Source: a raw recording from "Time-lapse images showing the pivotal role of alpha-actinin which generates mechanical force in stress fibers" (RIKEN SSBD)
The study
The authors compare mouse C2C12 myoblasts expressing an shRNA against all four isoforms of the actin crosslinker alpha-actinin (a knockdown) with cells expressing a non-targeting shRNA. The archive holds confocal time-lapse of stress fibers, FRAP of GFP-actin on a stress fiber, and 4-hour phase-contrast movies of sparse cells on fibronectin-coated glass or 2.3 kPa polyacrylamide gel.

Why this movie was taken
It is one of several recordings in a single-cell migration assay, collected to compare control and knockdown cells on the two substrates. This one is a non-targeting control on the soft gel, seeded sparsely and grown overnight. Grey is phase contrast (Nikon BioStation IM, 37 °C, 5% CO2), with no fluorescence and one panel. There are 25 frames, 10 min apart, from 0 to 240 min; 0.441 µm per pixel, field 353 x 265 µm. No stimulus or drug is recorded. Seven focal planes 2 µm apart were taken; the sharpest overall is shown throughout. Contrast is fixed, so bright halos can clip; drift and background are uncorrected. Whole-field brightness changes are probably instrumental, and stationary blurred rings or shading probably out-of-focus material or optics (both inferred).

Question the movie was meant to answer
How do the shape and position of a control cell on a soft gel change, if at all, over 4 hours?

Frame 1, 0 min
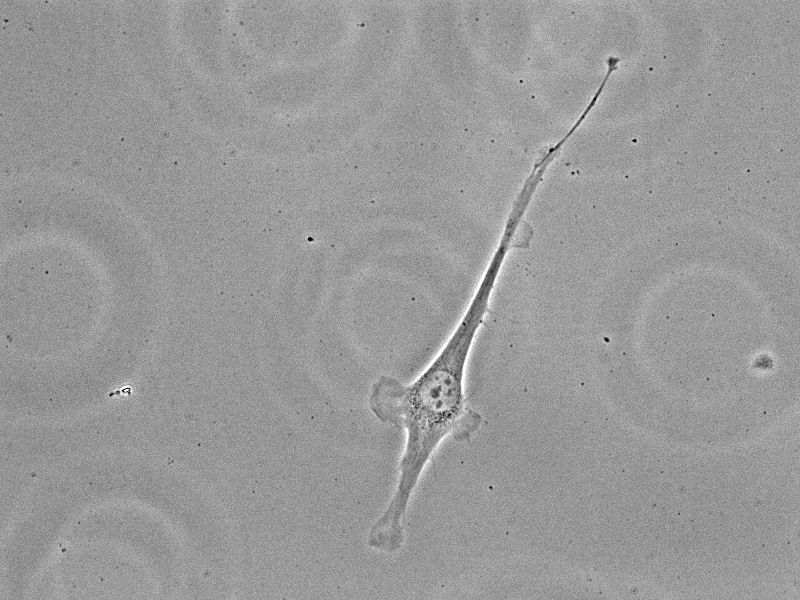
A lone C2C12 myoblast sits on a soft fibronectin-coated gel with no neighbour in view, so its shape and movement should reflect its own machinery acting against the substrate. In such cells, Arp2/3-driven actin polymerisation pushes out thin lamellipodia, integrins grip fibronectin, and myosin II pulls on actin bundles crosslinked by alpha-actinin to draw the body forward and free the rear. This control keeps its alpha-actinin; the assay asks how far such a cell moves and reshapes over 4 hours on a 2.3 kPa gel, where adhesions in many cell types mature less than on glass.

The cell is now stretched into a spindle about 240 µm long, but it has not settled on a single front. Thin, phase-grey lamellae fan out from both flanks beside the nucleus and from the tip of the shorter process, and a smaller one sits partway along the longer process. That longer process thins to a thread ending in a compact, phase-dense knob, probably a tail held by a remaining adhesion. The nucleus is intact, with several dark nucleoli, and granules, probably vesicles and other organelles, cluster beside it, mostly toward the shorter process. The cell looks healthy and in interphase; one frame cannot show its direction of travel.

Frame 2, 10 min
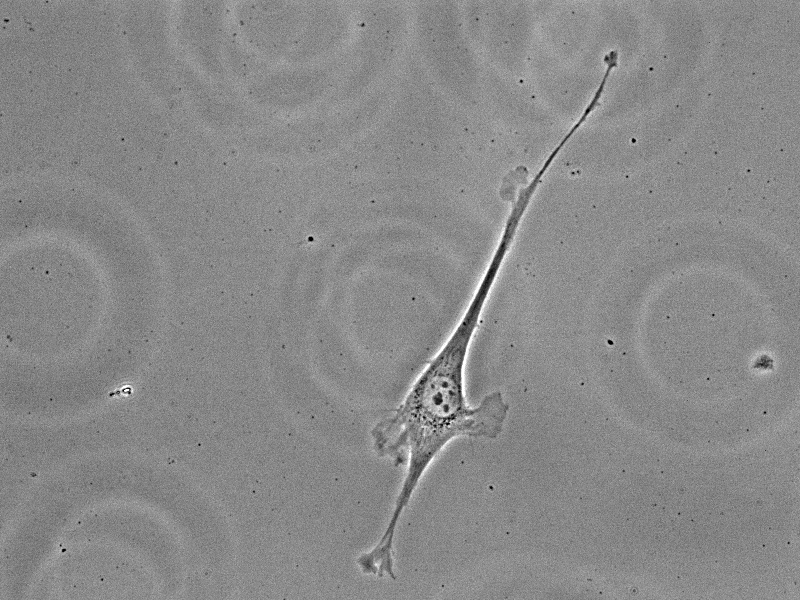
The cell keeps testing several directions at once, and no single lamella has yet won. Beside the nucleus, one flank lamella has pushed out about 12 µm into a broad sheet, while the opposite one has lost its smooth fan shape, becoming creased with dark ridges and displaced toward the shorter process. This fits actin polymerisation outrunning retrograde flow on one side, and probably weakly anchored membrane folding back on the other. Along the longer process, the small lamella has disappeared and another has opened farther out on the opposite side, so these protrusions turn over within 10 minutes.

The shorter process has narrowed and its tip has reached about 12 µm farther, splitting into prongs, probably where adhesions hold while the edge between them withdraws. The nucleus has moved only about 3 µm that way. The longer process has thinned to a thread over more of its length, but its end knob has not retracted, so the cell remains anchored at both ends.

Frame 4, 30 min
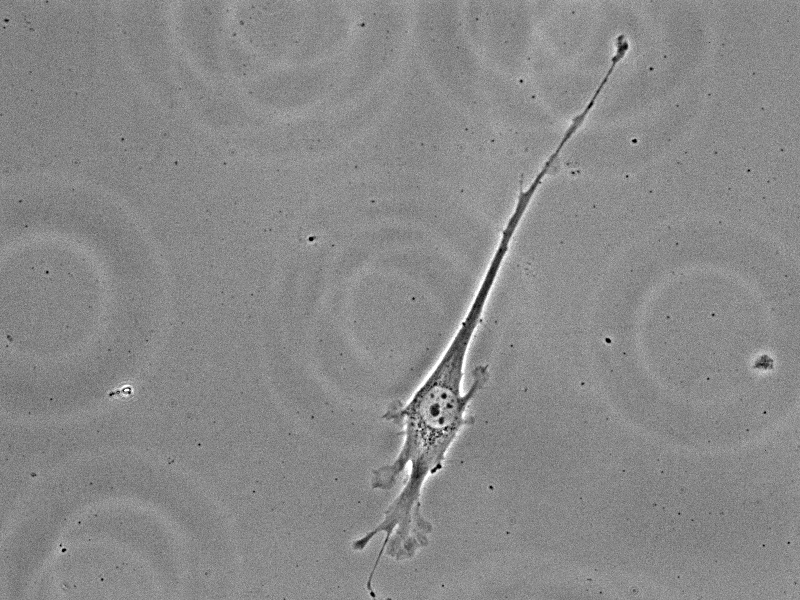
The cell is shifting protrusive activity from its flanks to the shorter process, without yet committing its body to that direction. The broad sheet beside the nucleus shrinks and is gone by 30 min, leaving narrow projections, while a lamella opens partway along the shorter process and a ruffled fan then spreads near its end. Flank adhesions probably stayed too weak to hold Arp2/3-driven sheets against retrograde flow and myosin pull, although local changes in Rac activity could do the same.

Beyond the fan, a thin thread now reaches past the earlier tip to the edge of the field, so it is at least partly new extension rather than only a fibre left by retraction. The opposite end knob briefly widened into two lobes and advanced about 8 µm outward. That corrects my reading of it as a passive tail: it is a motile tip. With both ends reaching outward, the nucleus moved only about 5 µm toward the shorter process, which fits opposing traction, though force is not measured here.

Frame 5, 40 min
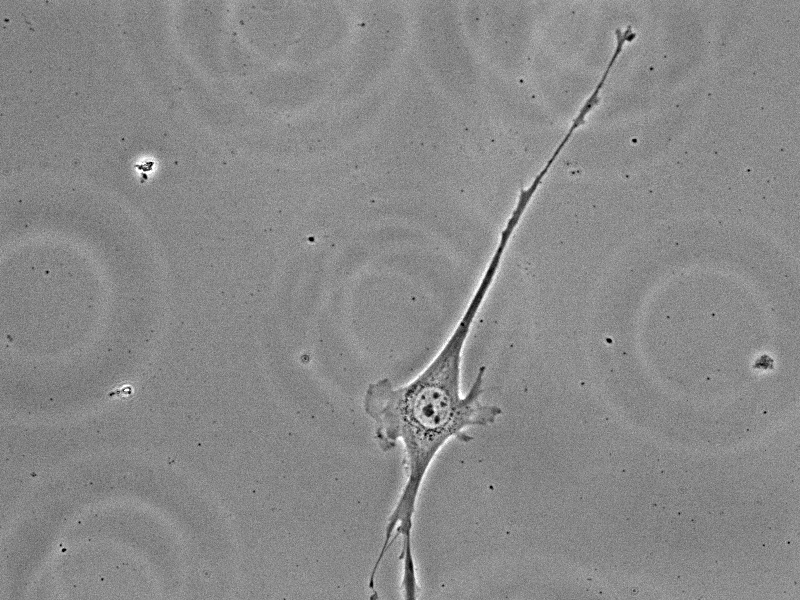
The cell has reopened its flanks while still lengthening at both ends, so the move away from flank protrusion that I described at 30 min was temporary. Beside the nucleus, a narrow projection has been replaced by a ruffled lamella about 30 µm wide reaching roughly 15 µm from the body, and the opposite flank has spread into a branched, pronged sheet. Arp2/3-driven assembly has probably restarted there, although a local drop in contractility would also favour spreading.

On the shorter process, the fan has given way to a dense, narrow prong that leaves the field at least 18 µm beyond the fan's old edge. The side lamella and the stubbier prong nearby have gone, probably retracted, leaving thin threads. The far tip of the longer process has forked and crept about 4 µm outward.

The nucleus shifted only 2–3 µm, sideways, and granules now ring it more evenly. The competing protrusions have reshaped the cell with little net displacement of its body.

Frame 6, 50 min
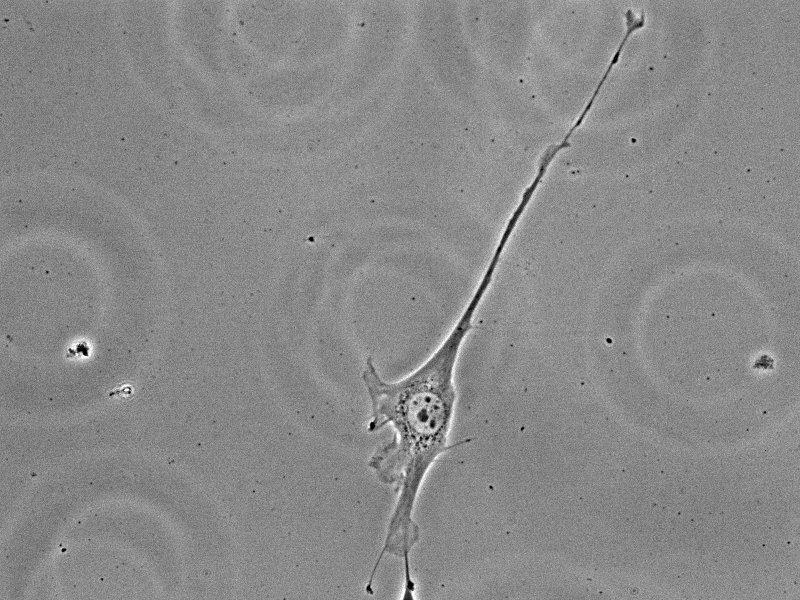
The cell has shifted its flank protrusion to one side, apparently by losing its hold on the other. The branched sheet beside the nucleus has collapsed to a single thin fibre, probably a retraction fibre still stuck to fibronectin, leaving that edge nearly smooth. On the opposite flank, the ruffled lamella has drawn in between outlying points, leaving a pronged, concave edge, while a new ruffled sheet has opened next to it toward the shorter process. Local adhesion loss under myosin pull, with Arp2/3 assembly restarting nearby, could explain both.

The tip of the longer process has splayed into a small fan and advanced about 8 µm, its largest step since 30 min, although the shaft behind it has thinned to a thread. On the shorter process, the dense prong has also thinned and a lamella has reopened behind it, so the distal end is probably retracting material while staying attached. The nucleus has moved about 4 µm toward the shorter process and the active flank, which is too little to call a commitment.

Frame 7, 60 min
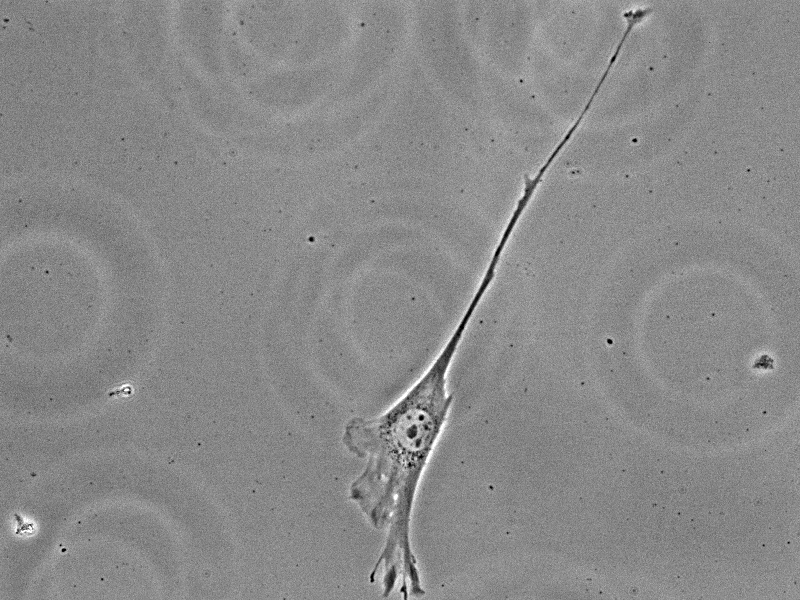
The cell body has made its first clear move, toward the shorter process and the active flank. The nucleus travelled about 9 µm in 10 minutes, twice its largest earlier step. The base of the longer process narrowed behind it, drawing the wide part of the body about 15 µm the same way, while its tip compacted into a dense, sideways-splayed knob without advancing. That tip still holds, so the thinning shaft is probably feeding cytoplasm into the body under myosin II contraction.

Ahead, the flank's pronged edge has become a rounded, ruffled lobe, and the neighbouring sheet has spread to join it along the root of the shorter process. The end of that process now divides into about four prongs, two with broad, dense ends, which weakens my idea that it was retracting material. On the opposite flank, the thin fibre has gone, leaving only a short spike. Front and rear are beginning to differ, though one interval cannot show that this polarity will last.

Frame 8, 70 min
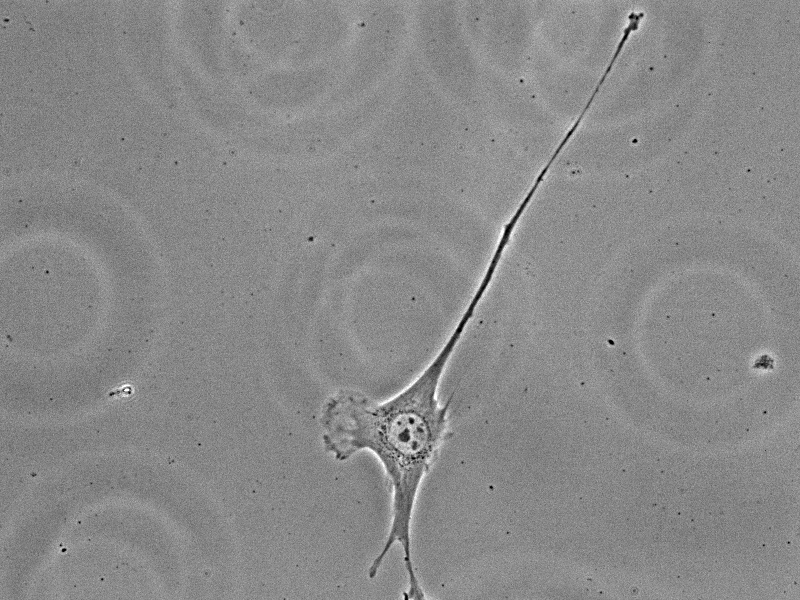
The cell has concentrated its flank protrusion into one fan beside the nucleus, which weakens the front I suggested toward the shorter process. The rounded lobe has advanced about 10 µm into a ruffled lamella roughly 30 µm across, while the adjoining sheet has withdrawn, leaving a smooth, concave edge. Arp2/3-driven growth probably continues where new adhesions hold, and myosin II pulls in the unsupported edge; competition for actin or Rac activity is another possibility. Short spikes and a faint ruffle on the opposite flank show that protrusion there is not fully suppressed.

The shorter process has gone from about four prongs to two in view, so some of its adhesions have probably let go. On the longer process, the small spur is gone and a similar swelling sits about 23 µm nearer the body, consistent with inward transport if it is the same material. The far tip has lost its sideways splay but still holds. The nucleus moved only 2–3 µm, mostly toward the fan, so the 60 min surge was not sustained.

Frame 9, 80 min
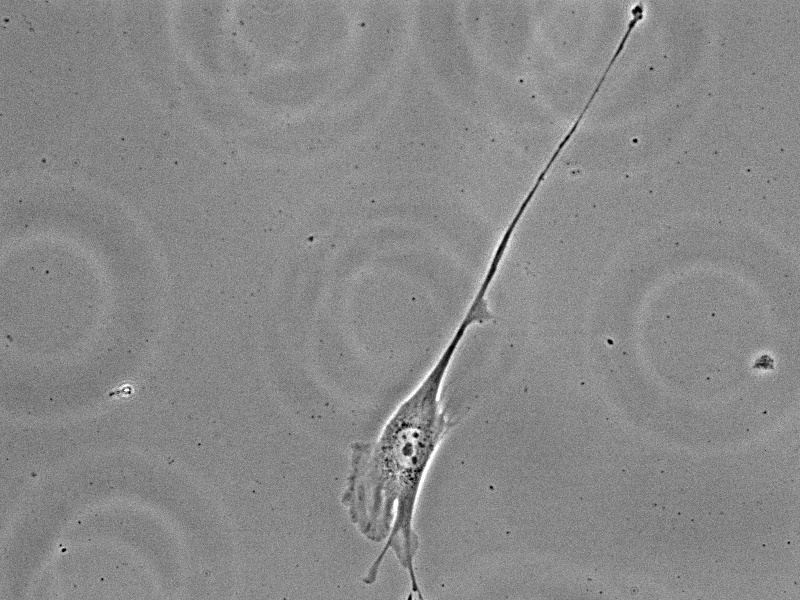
The cell has turned its flank protrusion toward the shorter process, so protrusion and body movement now point the same way. The fan beside the nucleus has lost its sideways reach and become a ruffled lamella whose leading margin lies about 35 µm farther along, filling the edge that was concave. Arp2/3-driven growth probably continued on that side while the older margin detached, and the lengthwise ridges suggest weakly anchored, folding sheet. A thin lamella has also opened between the shorter process's prongs. I discounted that front too early at 70 min.

The nucleus moved about 6 µm the same way. Its outline narrowed from about 18 to 13 µm, but its nucleoli drew only about a tenth closer together across it. Actin bundles flanking it in a slimmer, more tapered body may squeeze it mildly, while dense cytoplasm along one edge probably hides part of its width.

On the longer process, a triangular lamella has opened nearer the body than the earlier swelling, which has gone; its size suggests local protrusion rather than transport alone. The far tip still holds and crept about 3 µm outward, so the rear has not released.

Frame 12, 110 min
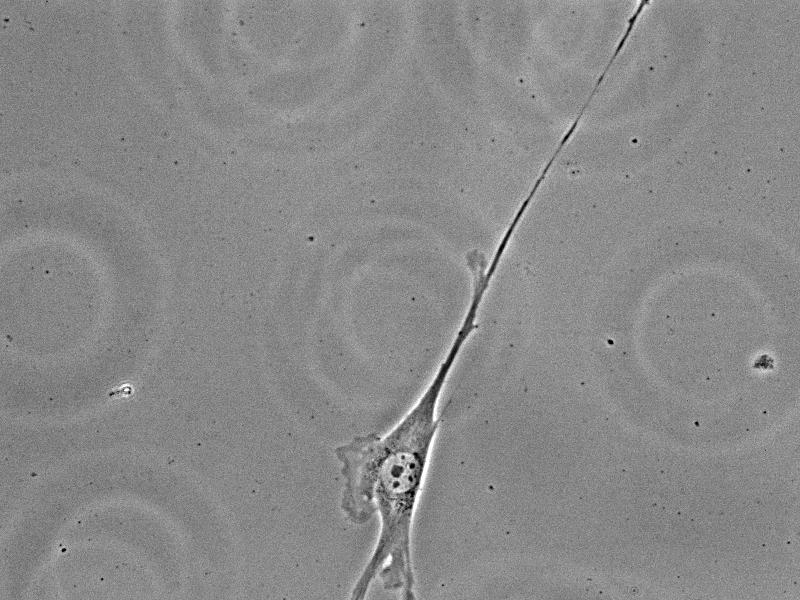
The cell keeps moving its body toward the shorter process, although its flank front collapses and has to be rebuilt. The nucleus advanced about 11 µm in small steps of roughly 3–5 µm, so this is steadier than the 60 min surge. The flank lamella was lost by 90 min, leaving a concave edge with a dark ruffle at one corner. That corner stretched into a pointed projection, and by 110 min a ruffled sheet about 40 µm long had reopened beside the nucleus. A few surviving adhesions probably gave renewed Arp2/3-driven growth its footing.

The shorter process fanned out, partly retracted one prong to a dense clump with a trailing thread, then extended two prongs beyond the field. The longer process's tip has also crept out of view, so the rear still has not released; a paddle-like lamella on its shaft points away from the body.

The nucleus re-rounded to about 17 µm wide as the body broadened, so the earlier narrowing was reversible. It also began to turn in the plane of the gel: its nucleoli kept their arrangement but swung through about 40°, mostly after 90 min, where before they had only rocked to and fro. Something is probably applying an off-centre pull to the nucleus, though the source is not visible.

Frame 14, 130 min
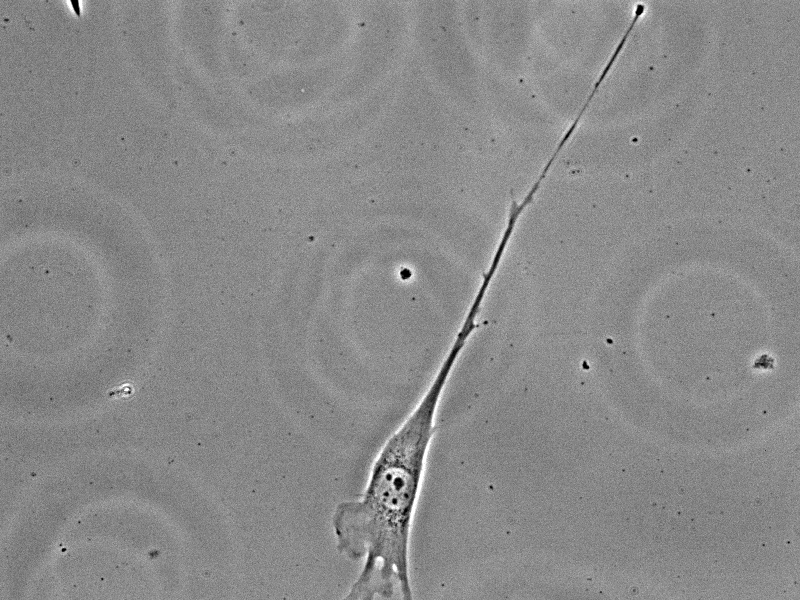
The cell has begun to look more polarised, with protrusion gathering ahead of the nucleus and the rear giving ground for the first time, and its nucleus spins as it advances. The flank sheet first broke into a ruffled lamella, a narrow spike and a small remnant nearer the shorter process. By 130 min the first two were gone, leaving a smooth edge, while a rounded lobe about 24 µm long had opened ahead. Adhesions behind probably failed under myosin II pull as Arp2/3 assembly continued in front. The shorter process's prongs are now joined by thin, perforated sheet.

The nucleus barely advanced by 120 min, then moved about 5 µm. Over the same 20 minutes its nucleoli swung together through about 110°, the way they had begun turning by 110 min, so the nucleus rotated as a unit. Uneven actin flow beside the changing flank or dynein pulling on microtubules could supply the torque; dynein is reported to rotate nuclei in motile fibroblasts (a study cited in PMC3972233). Neither is visible here.

Meanwhile the longer process's tip came back into view as a compact knob, at least 4 µm inward, so its hold is slipping, though the shaft still sprouts small lamellae. A dense, pointed structure has entered far away, probably a neighbour's process; with no contact, any influence on this cell is unknown.

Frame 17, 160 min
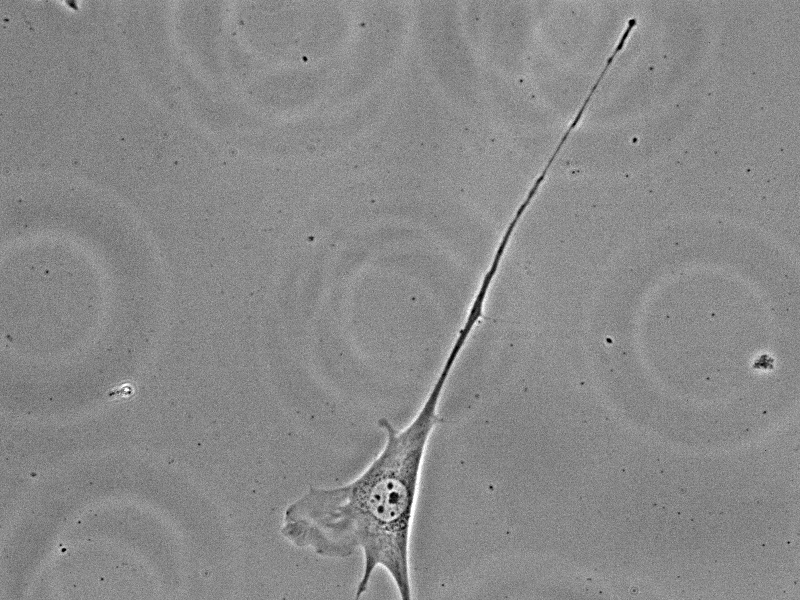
The cell has swung its main protrusion out to one flank, so the front ahead of the nucleus that I described at 130 min did not last. That lobe was gone by 140 min, while a small ruffle opened behind the nucleus. By 150 min two ruffled lobes flanked a concave edge, and by 160 min a single creased lamella about 30 µm across had advanced roughly 17 µm farther sideways. Arp2/3-driven assembly probably filled in between the lobes' adhesions; the creases suggest that parts of the sheet are still loosely attached. A hooked projection remains near the base of the longer process.

The thin sheet joining the shorter process's prongs has withdrawn, leaving an open gap. The longer process's knob crept about 7 µm inward, mostly by 150 min, and its shaft lost most side lamellae, consistent with continued slow rear slippage under myosin II pull.

The nucleus moved only about 5 µm, edging slightly toward the new lamella at the end; the body has not yet followed it. It kept rotating the same way, by about another 40°, but more slowly than before 130 min.

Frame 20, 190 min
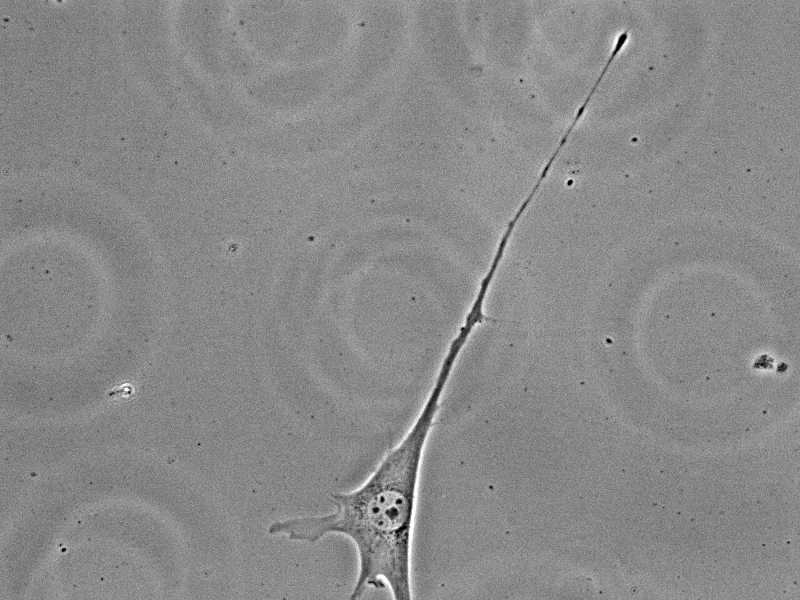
The cell has lost its broad sideways lamella and rebuilt a narrower one in the same direction, still without turning its body to follow. By 170 min the sheet had collapsed to a dense fibre about 39 µm long, probably as most adhesions failed under myosin II pull while the outermost held. By 180 min the fibre had gone, but a dense fragment remained at its tip's position, probably torn off and left on fibronectin, though an unresolved tether is possible. A small pronged lamella nearer the nucleus then extended about 19 µm in 10 minutes, reaching that spot, where the fragment no longer shows as a separate body; it was probably taken up or dislodged. Adhesive residue or a surviving tether may have guided the lamella; chance is also possible.

The nucleus moved only about 5 µm, toward the shorter process, where a dark ruffle has appeared between the prongs. It also rotated about another 45° in the same sense, so the turning outlasts individual flank protrusions. The longer process's knob withdrew about 7 µm, mostly after 180 min, while its distal shaft thinned between dense beads. Rear retraction is therefore quickening, but the tip still appears to resist.

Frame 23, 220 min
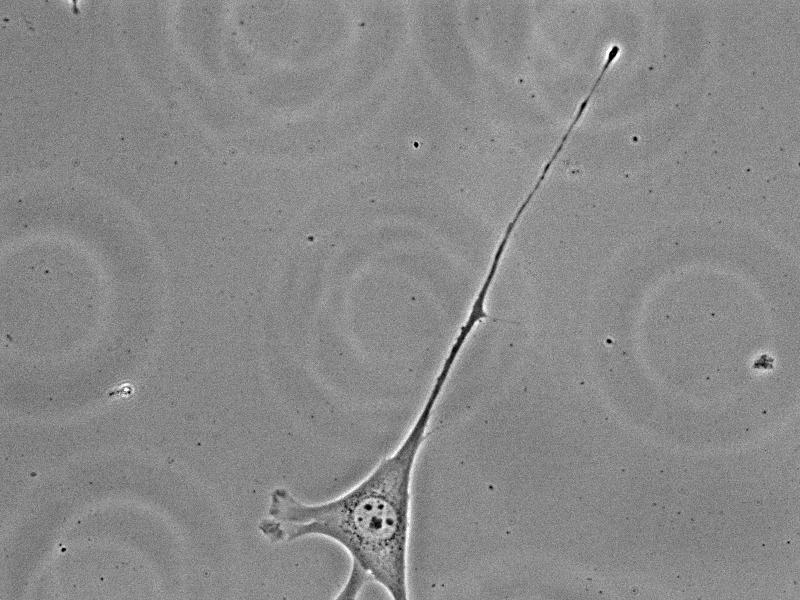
The cell body has started to follow its sideways front, the turn that was missing at 190 min. By 200 min the pronged lamella had reached about 9 µm farther on a thin stalk, while a second fan had opened on the same flank toward the longer process. By 210 min both had collapsed, one to a stub with a dense tip and the other to a fibre with a knob. A broad-based, two-lobed ruffled lamella then filled in to about the knob's position, with the body tapering into it. The knob's adhesion probably held against myosin II pull and gave Arp2/3-driven growth a footing.

The nucleus moved about 7 µm, mostly sideways and after 210 min, and rotated a further 50° or so in the same sense as before. The longer process's tip crept about 5 µm outward by 210 min, then withdrew about 12 µm in 10 minutes, its largest single retreat so far, so rear retraction is stop-and-go. Beads and a spur on its shaft barely moved, meaning only the distal end shortened. The ruffle between the shorter process's prongs has gone.

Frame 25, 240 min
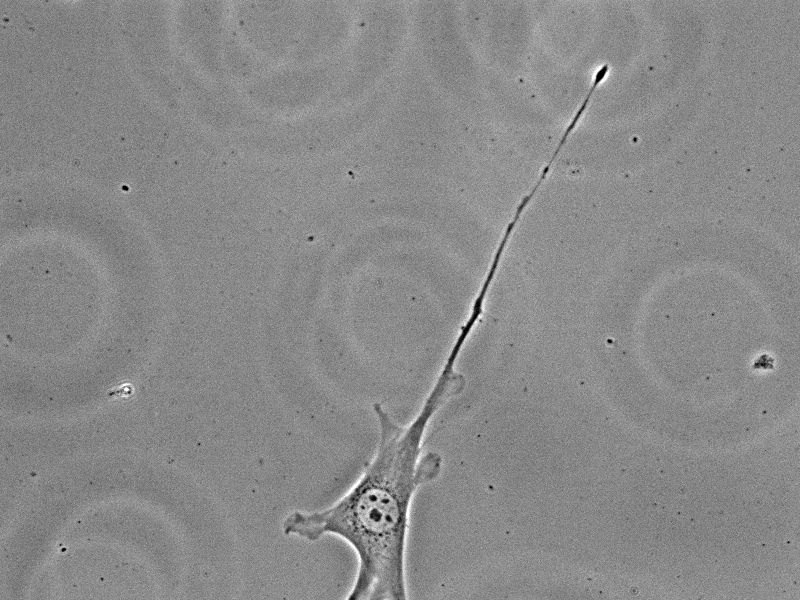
The cell has not carried through the sideways turn I described at 220 min, and has reopened protrusions around the root of its longer process. The two-lobed lamella collapsed by 230 min to a narrow, split point with a thin fibre ahead, probably as most adhesions failed under myosin II pull. It then re-ruffled, ending about 10 µm short of its earlier reach. Meanwhile a faint lamella on that flank became a pointed prong, and rounded lobes opened on the opposite flank and along the shaft. Arp2/3-driven assembly is probably restarting at several sites. The nucleus held still, then moved about 3 µm back toward the longer process while turning another 15° or so.

The longer process's tip withdrew about 10 µm in two similar steps, while beads nearer the body stayed put, so the rear is shortening from its end.

Over 4 hours this control remained elongated and moved its body by about 60 µm, mostly toward the shorter process, as its flank lamellae repeatedly formed and collapsed without a lasting front. Its nucleus turned through about three quarters of a circle after 100 min, always the same way.

